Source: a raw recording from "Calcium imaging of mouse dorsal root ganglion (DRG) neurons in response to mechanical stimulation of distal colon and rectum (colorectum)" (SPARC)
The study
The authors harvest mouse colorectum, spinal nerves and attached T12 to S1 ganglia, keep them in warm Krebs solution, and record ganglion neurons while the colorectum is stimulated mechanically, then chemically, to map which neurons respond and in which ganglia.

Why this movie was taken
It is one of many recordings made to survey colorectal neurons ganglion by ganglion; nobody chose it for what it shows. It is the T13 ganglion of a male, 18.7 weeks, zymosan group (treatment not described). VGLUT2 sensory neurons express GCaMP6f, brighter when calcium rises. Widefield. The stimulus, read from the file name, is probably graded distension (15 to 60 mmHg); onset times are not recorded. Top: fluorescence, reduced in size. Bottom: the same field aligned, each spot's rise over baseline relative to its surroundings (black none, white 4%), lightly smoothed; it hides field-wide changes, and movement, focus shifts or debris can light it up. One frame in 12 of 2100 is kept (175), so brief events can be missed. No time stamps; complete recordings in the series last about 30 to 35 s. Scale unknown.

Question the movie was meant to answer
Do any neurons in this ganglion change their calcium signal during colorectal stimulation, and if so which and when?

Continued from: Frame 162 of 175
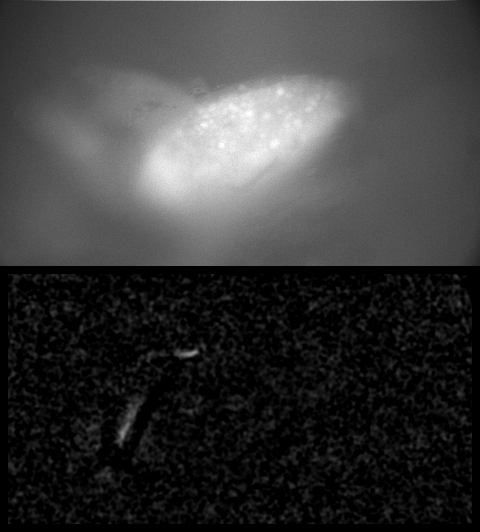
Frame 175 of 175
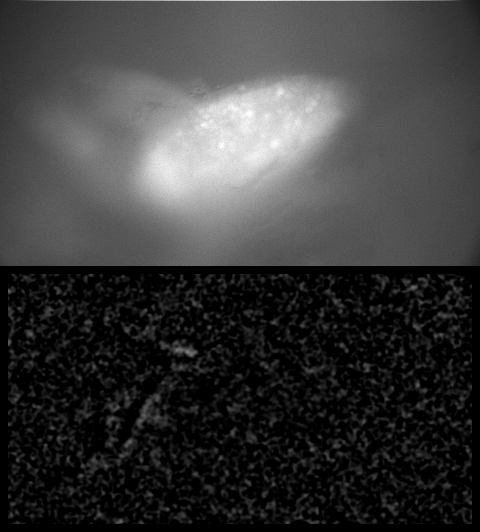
The recording ends with the ganglion at rest and no neuron showing a convincing calcium rise over the last 2.5 s or so. The far-end neuron stays quiet, and the somata remain well enough in register for a sustained response to stand out; the flicker is coarser at the last frame, so a weak one there could be missed.

The nerve and adjoining end of the ganglion hold a slight bend through 173, with only small swings, while the cleft streak weakens by 173. By 175 the border bands are fainter, with bright and dark sides exchanged, and the flecks on the nerve look sharper, so the nerve is probably still settling after the last pull. No fifth pull follows.

Across the recording, the far-end neuron's rise from about frame 75, peaking at 92 and almost gone by 106, remains the best candidate, with a weaker return near 120 to 130. Neither rise began with a pull, and the strongest pull evoked none, so ongoing or delayed firing is likelier than a simple response to distension.

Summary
The T13 ganglion houses sensory somata, some of which may carry colorectal stretch signals through the splanchnic nerves. Spikes invading a VGLUT2 soma admit calcium through voltage-gated channels and brighten GCaMP6f; pumps and mitochondria then clear it.

The whole ganglion was pulled aside and released four times, at about frames 27 to 52, 62 to 85, 93 to 118 and 125 to 150, and each pull was larger than the last (about 0.6% to 2.5% of its length). A second distension recording of this ganglion repeats this pattern almost frame for frame, and its two shear recordings do not. These are therefore probably the four pressure steps. Published steps by this method last 5 s (PMC6513768), which gives about 0.2 s per frame and 35 s in all.

One compact, soma-sized spot near the upper rim at the far end began to brighten at about frame 75, late in the second pull. It peaked near 92 with the tissue at rest and was almost gone by 106, during the third pull. A weaker rise followed from about 120 and faded after 130. Calcium entry during repeated firing, then clearance, is the likeliest reading.

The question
The movie answers this partly. One neuron probably raised its calcium: the far-end candidate, absent at frames 1 and 53, clearest at 85 to 95, weaker at 123 to 128, and not detectable at 175. A soft patch between mid-ganglion and the far end also brightened briefly near 40, 73, 83, 93 and 136; it may be a deeper neuron firing a few spikes, but it is faint. Bands at the cleft and nerve-side border are tissue displacement, and the thin crescents are dust on the optics.

The far-end rise did not follow the probable steps. It started about 2.5 s into the second, outlasted it, fell during the third, and nothing rose with the fourth, the strongest. Ongoing or delayed firing fits better than a simple response to stretch. Pressure was not logged, so the steps are inferred. Brief, weak, deep or ganglion-wide responses could have been missed, so silence elsewhere does not show that other colonic afferents are absent.

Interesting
1. The same far-end spot brightens again, as strongly, in a shear recording of this ganglion labelled as the same layer, and not in the two recordings labelled as another layer. That favours a real cell over a drifting particle. It could be an afferent answering both distension and shear, a class known from lumbosacral ganglia (PMC6513768), or a neuron firing spontaneously. Confidence that it is a cell is fairly high; in its drive, low. Recording the same plane without stimulation, then repeating each stimulus, would decide.

2. The soft patch rises within two or three frames and fades over about 1.5 s, much as GCaMP6f does after a spike (PMC6513768). Confidence is low, because each rise is under 1%. Confocal imaging at several depths, without dropping frames, could show whether one deeper soma fires there.

3. The ganglion's displacement can serve as a stimulus marker where none was recorded. The four graded pulls are certain; that they are 15, 30, 45 and 60 mmHg is probable. Logging pressure beside the image would test it, and would show whether any afferent fires at a fixed delay after a step.

